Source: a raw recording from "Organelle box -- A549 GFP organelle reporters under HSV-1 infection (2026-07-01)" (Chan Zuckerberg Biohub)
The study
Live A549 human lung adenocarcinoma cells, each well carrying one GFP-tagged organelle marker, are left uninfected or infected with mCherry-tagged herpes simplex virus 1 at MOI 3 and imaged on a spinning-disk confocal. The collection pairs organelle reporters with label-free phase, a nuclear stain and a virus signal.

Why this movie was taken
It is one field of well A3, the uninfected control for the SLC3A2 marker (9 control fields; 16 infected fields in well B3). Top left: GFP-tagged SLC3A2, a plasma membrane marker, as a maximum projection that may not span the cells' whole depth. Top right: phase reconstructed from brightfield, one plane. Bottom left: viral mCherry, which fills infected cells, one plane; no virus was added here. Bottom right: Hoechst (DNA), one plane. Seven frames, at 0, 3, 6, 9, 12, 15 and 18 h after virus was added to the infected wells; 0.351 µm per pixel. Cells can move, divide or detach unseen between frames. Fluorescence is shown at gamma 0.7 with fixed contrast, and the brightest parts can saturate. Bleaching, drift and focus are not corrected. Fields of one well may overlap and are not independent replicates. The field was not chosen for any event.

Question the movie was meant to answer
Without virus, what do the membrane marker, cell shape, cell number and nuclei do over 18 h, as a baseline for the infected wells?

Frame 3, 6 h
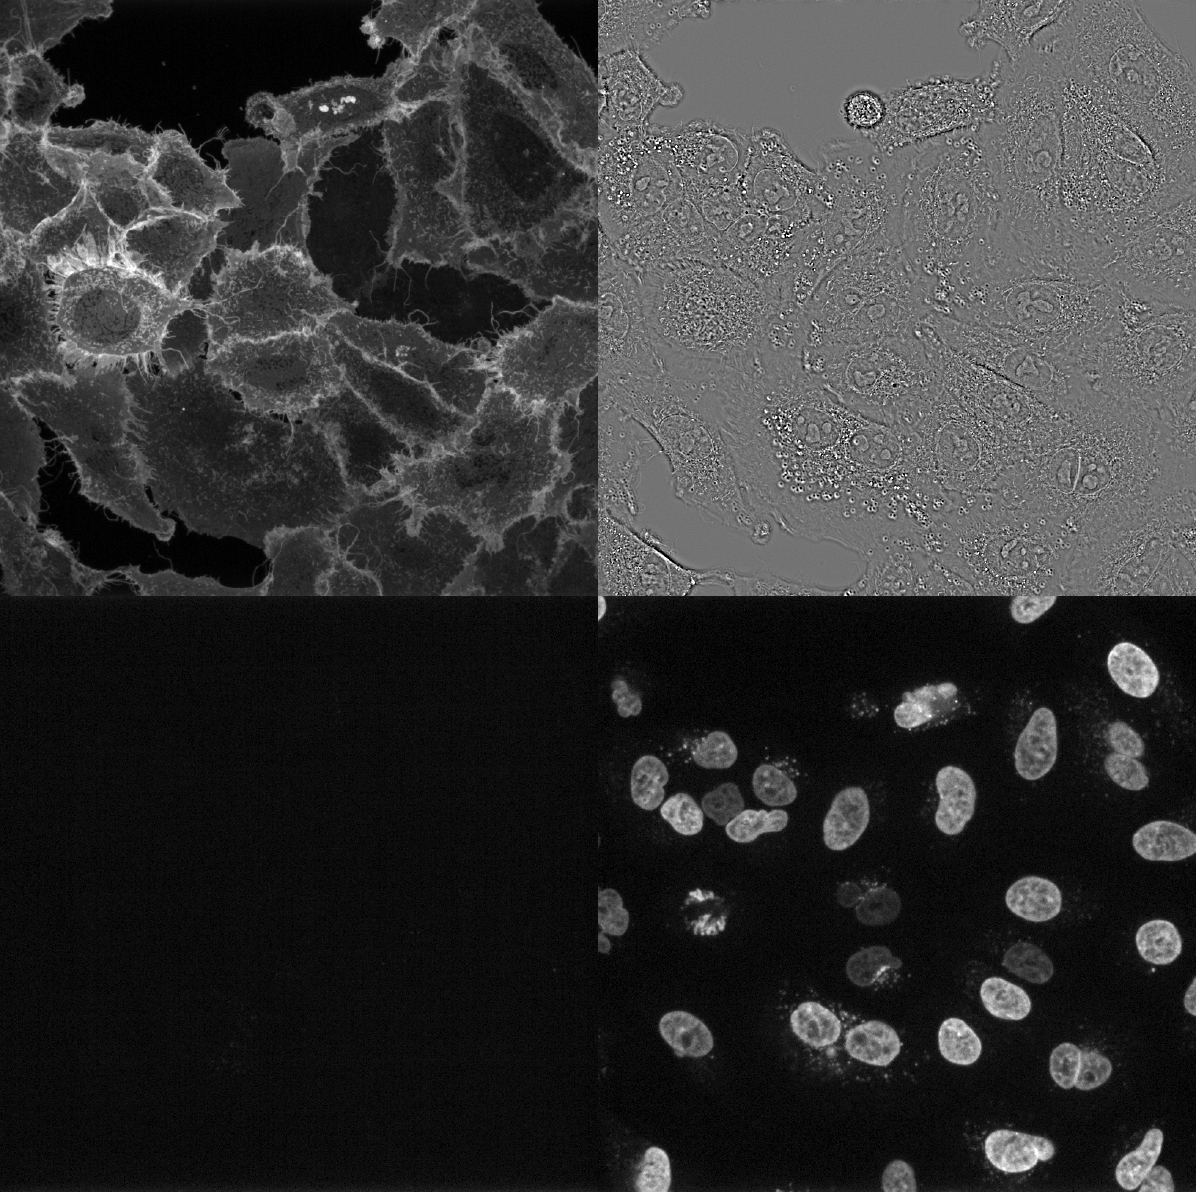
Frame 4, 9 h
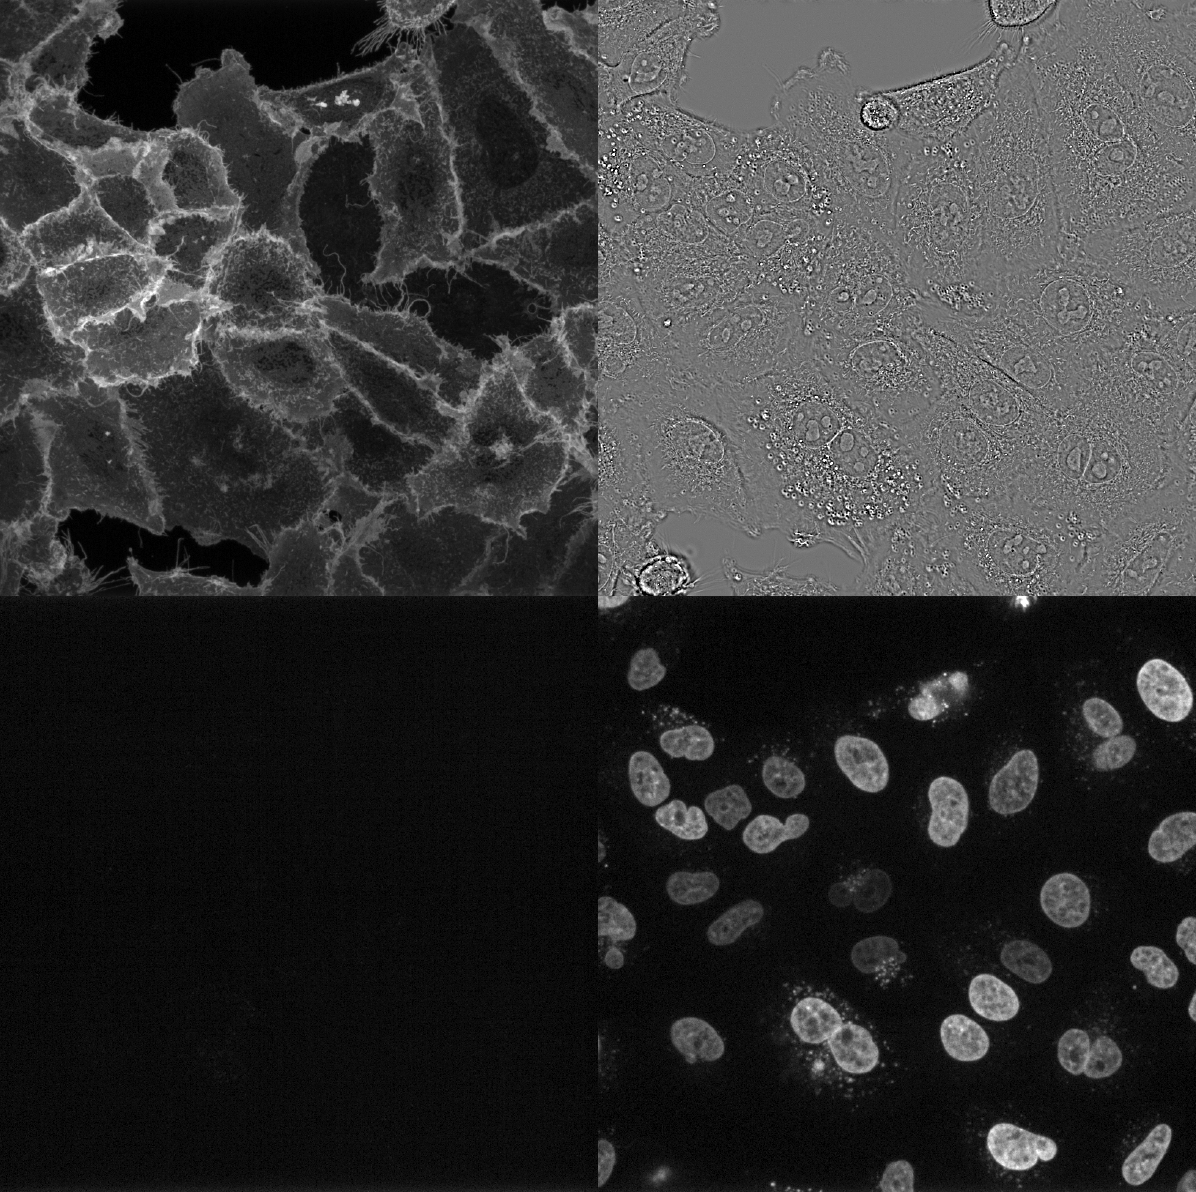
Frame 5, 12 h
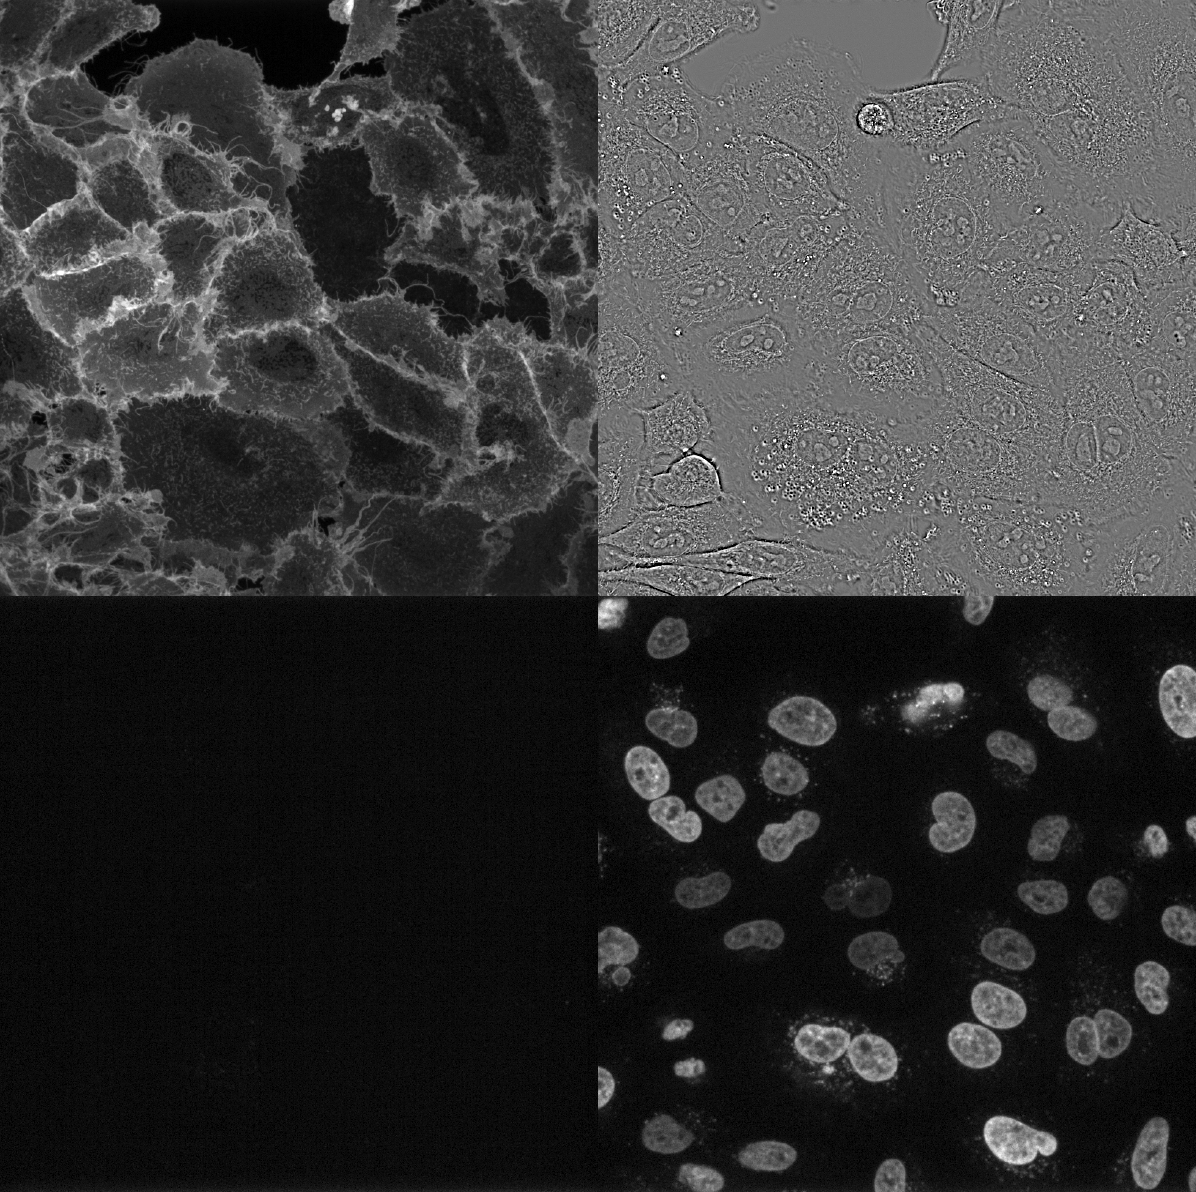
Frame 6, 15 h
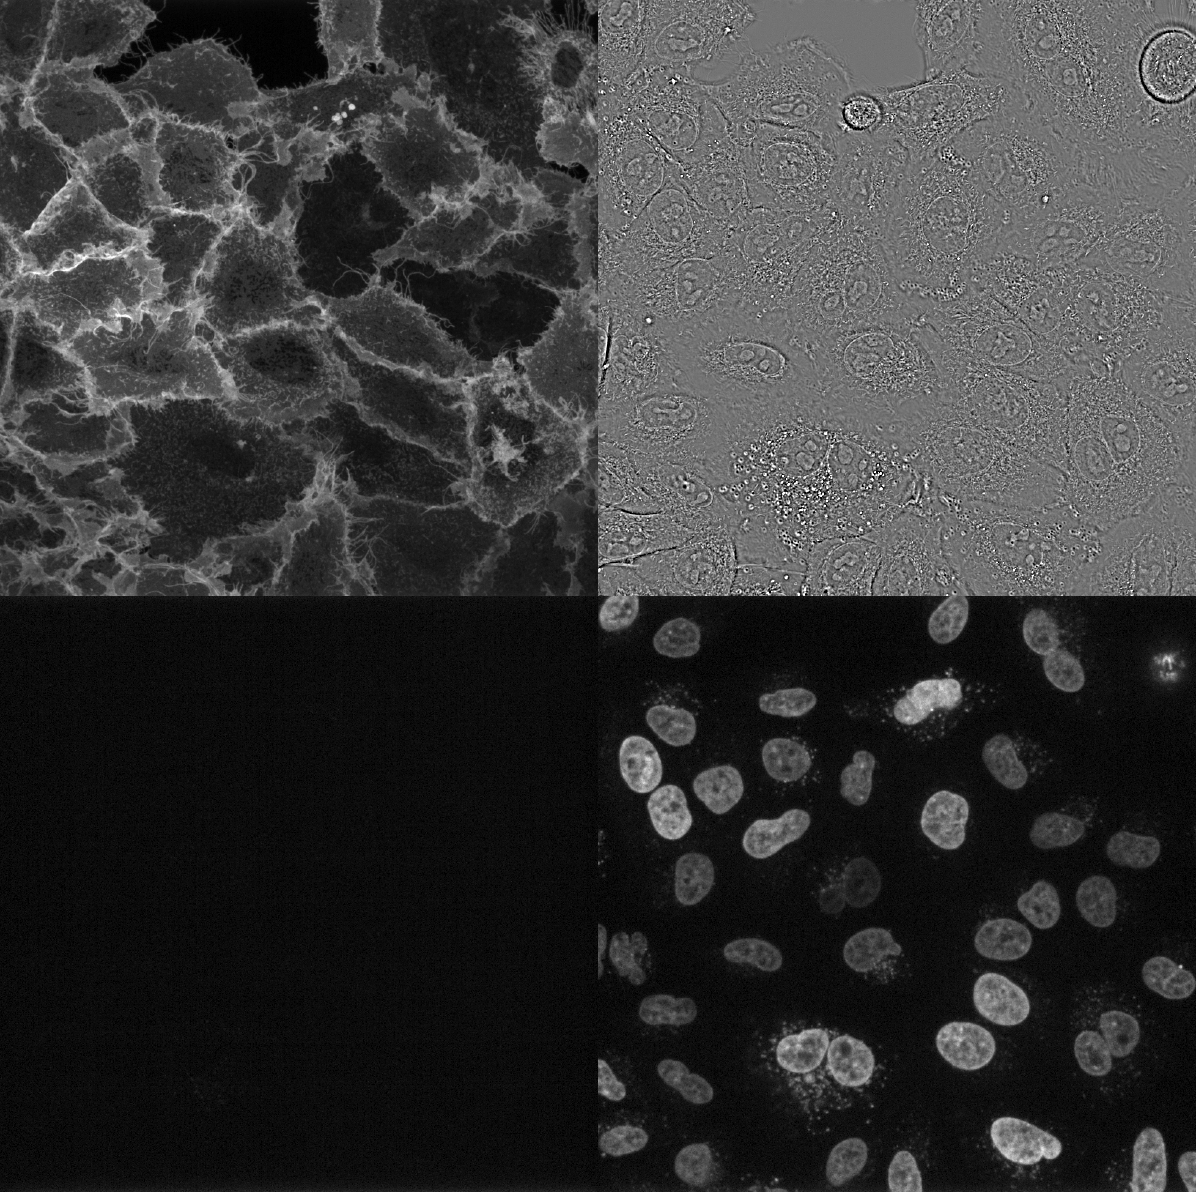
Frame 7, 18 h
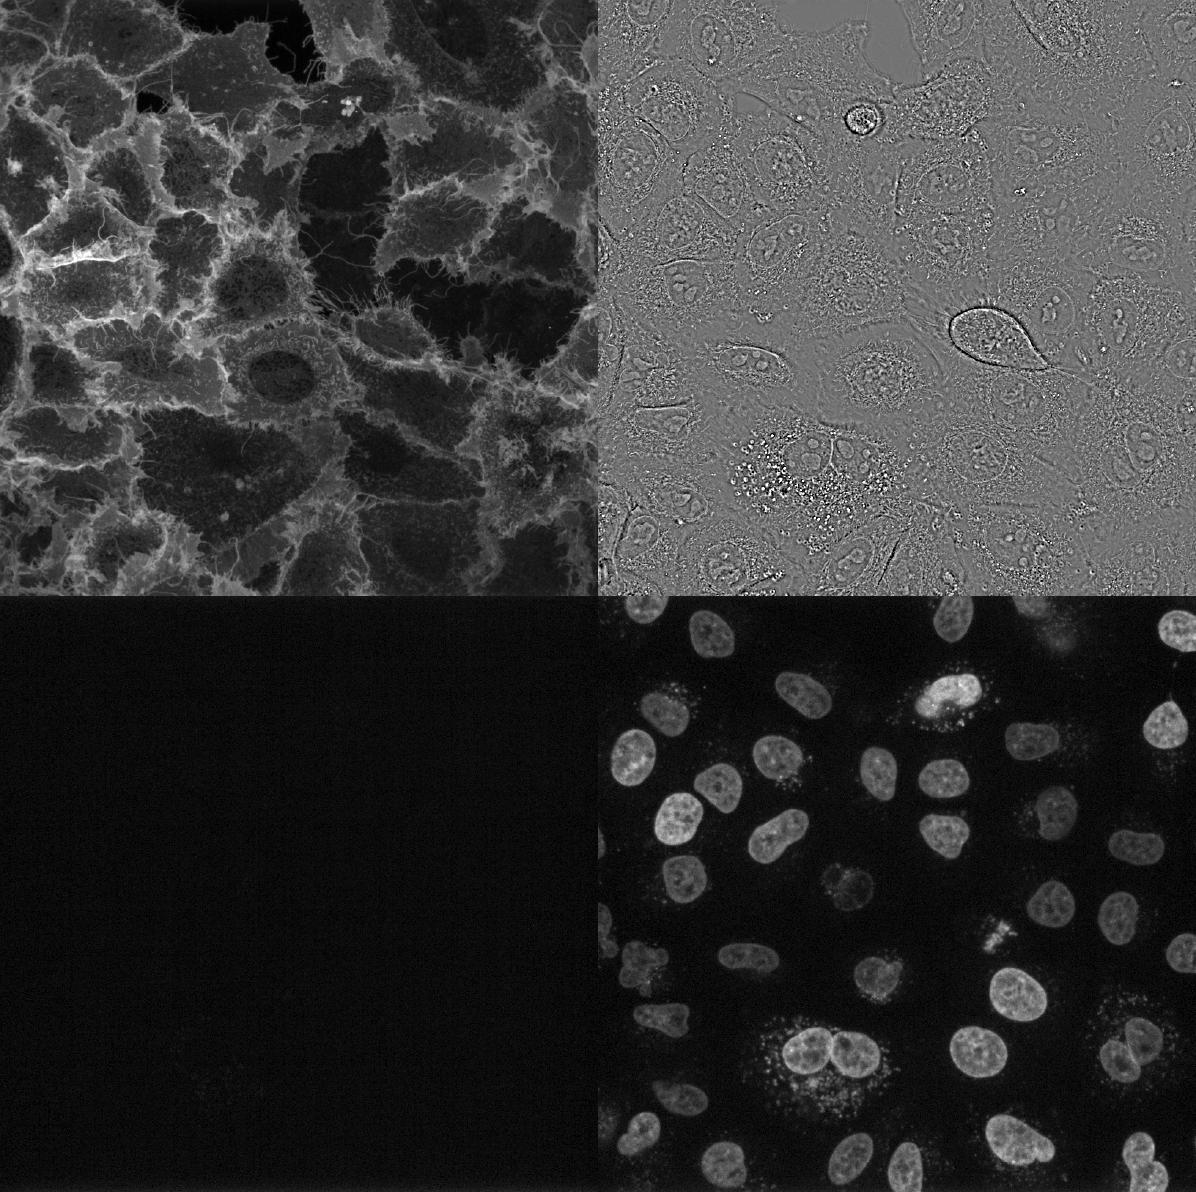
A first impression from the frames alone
Pointed daughter nucleus with a Hoechst-positive thread toward its sister. Seen: short condensed DNA bodies in a rounded cell at 15 h are replaced at 18 h by two decondensed nuclei, the lower one drawn to a point with a thin Hoechst thread toward the other. Inference: this is a chromatin bridge that outlasted mitosis and is deforming a re-formed nucleus, so nuclear misshaping arises here without virus. The nucleus traced to this site looked unusually large and bright before mitosis, which could mean replicated DNA or higher ploidy. Established elsewhere: unresolved bridges can produce buds and micronuclei. Only one frame shows the thread, and the movie ends before its fate is known.

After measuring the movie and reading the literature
DNA strand points from newborn nucleus to sister
In one uninfected cancer cell that had apparently just divided, one new nucleus is teardrop-shaped with a short strand and a bead of DNA dye pointing at the presumed sister nucleus, probably DNA that failed to separate, although a continuous strand was not shown.

First, what was not or could not be shown. There is one event, in one frame and one optical plane. Continuity of the thread fails in the middle: with the bead's edge excluded, the central 4 µm has no significant signal (p 0.10). Z-stacks, full-depth data, frames through anaphase, and lamin or midbody labels were unavailable.

When a cell divides, DNA that remains entangled or fused can stay stretched between the daughter nuclei. The first reader proposed this for one uninfected A549 cell at the right edge. A large bright nucleus is present from 6 to 12 h. At 15 h the cell is round with condensed DNA, at an unresolved mitotic stage. At 18 h two decondensed nuclei flank the site. The lower is a teardrop: a stub of about 3 µm leaves its tip, a bead lies further along the line, and a faint piece meets the upper nucleus. A phase-bright body and a membrane line cross near the axis, where a midbody would be expected; its identity is inferred.

Several measurements weaken the case. The tip angle ranks 36th of 286 smooth nuclei and the nucleus is almost round (aspect 1.10), although its one-sided sharpening ranks 8th. Bead-like spots lie in 265 of 954 internuclear corridors, and 79 meet bead, stub and clean-flank criteria; of 24 viewed, only this one looked like a thread. In a separate screen of 829 nucleus-frames, none of the 39 other viewed candidates did. A sister pair followed through division in the same well shows none.

Display processing is an unlikely source. Hoechst is one plane, so no projection superimposed the pieces, and no averaging was stated. Gamma 0.7 exaggerates faint signal, and downsizing and compression blur it, but neither would be expected to create an isolated bead and a collinear stub. The single plane could however hide a continuous strand or cut a fold into pieces; three-hour sampling hides the division.

A chromatin bridge, intact or recently broken, remains the best reading (about 75%). That it pulled the nucleus to a point is untested. Unusual ploidy is unsupported. Hoechst and light may contribute, as a related dye does elsewhere.

The record reports nothing on this. The biology is established: bridges persist into early G1 (PMC4718638), last a median of ten hours (PMC7347108), and deform daughter nuclei (PMC12528419). Nothing new in kind remains. This one uninfected cell is only a caution that a pointed nucleus can occur without added virus; it gives no frequency.

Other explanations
Probabilities are exclusive and with the main reading (75%) total 100%.

1. Hoechst-positive cytoplasmic puncta by chance in line, about 12%. For: bead-like spots lie in 28% of corridors, and bead plus stub plus clean flanks in 8%. Against: this cell's puncta cluster on the opposite side; the stub is continuous with a tapering contour; the corridor is otherwise clean.

2. Envelope fold or migration-drawn tail unrelated to the sister, about 7%. For: comparable tip angles occur in about 13% of smooth nuclei. Against: it does not explain the bead or the upper piece.

3. Not sisters, about 5%. For: division unseen, upper nucleus at the edge, entry from the right possible. Against: no mitotic figure remains at 18 h and the two flank its site.

4. Imaging or display artefact, about 1%. See full report.

Within the main reading, an already broken bridge is at least as compatible with the dark mid-gap as an intact one. Cause (intrinsic instability, fused chromosomes, or Hoechst and light) cannot be separated: all fields are stained and illuminated.

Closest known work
Nearest: PMC12528419 (opened, passages): BE colon carcinoma and HeLa cells with intact chromatin bridges in cytokinesis have nuclei under LINC- and lamin-dependent tension, elongated parallel to the bridge (x/y > 1). Same: late-division pair, bridge, misshapen nucleus. Different: here one teardrop with aspect only 1.10, so its elongation result is not reproduced; different cell line; no tension test.

PMC4718638 (opened, passages): bridges in vHMEC, PtK1 and HeLa often survive anaphase into early G1 and may lead to abnormally shaped nuclei. Same stage; not A549.

PMC7347108 (opened, passages): induced bridges last a median of about 10 h and break by actomyosin force. The under-3-h age here fits.

PMC12940321 (opened, passages): review mentioning spontaneous bridges and nuclear tension.

PMC2851613 (opened, passages): live HeLa; bridges give micronuclei and buds.

PMC10509460 (opened, passages): SiR-Hoechst with light causes anaphase bridges; relevant to cause, different dye.

PMC10131833 (not opened; abstract start): persistent bridges at the cleavage plane.

Left as new: nothing in kind, only a probable single example in this dataset.

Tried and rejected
A ridge detector and a protrusion detector were swamped by puncta; the second missed the known case and the first did not rank it among those printed, so neither counts as a negative. A first corridor test needed a stub of 8 px and missed the known case (stub 7 px); its stub count is discarded. The corrected test recovers the case but is not specific: 79 of 954. The first gap test was contaminated by the bead's edge and is superseded by a check. Ploidy from integrated Hoechst was rejected (single plane, bleaching, possible saturation). Calling the 15 h figure a bridged anaphase was not accepted.

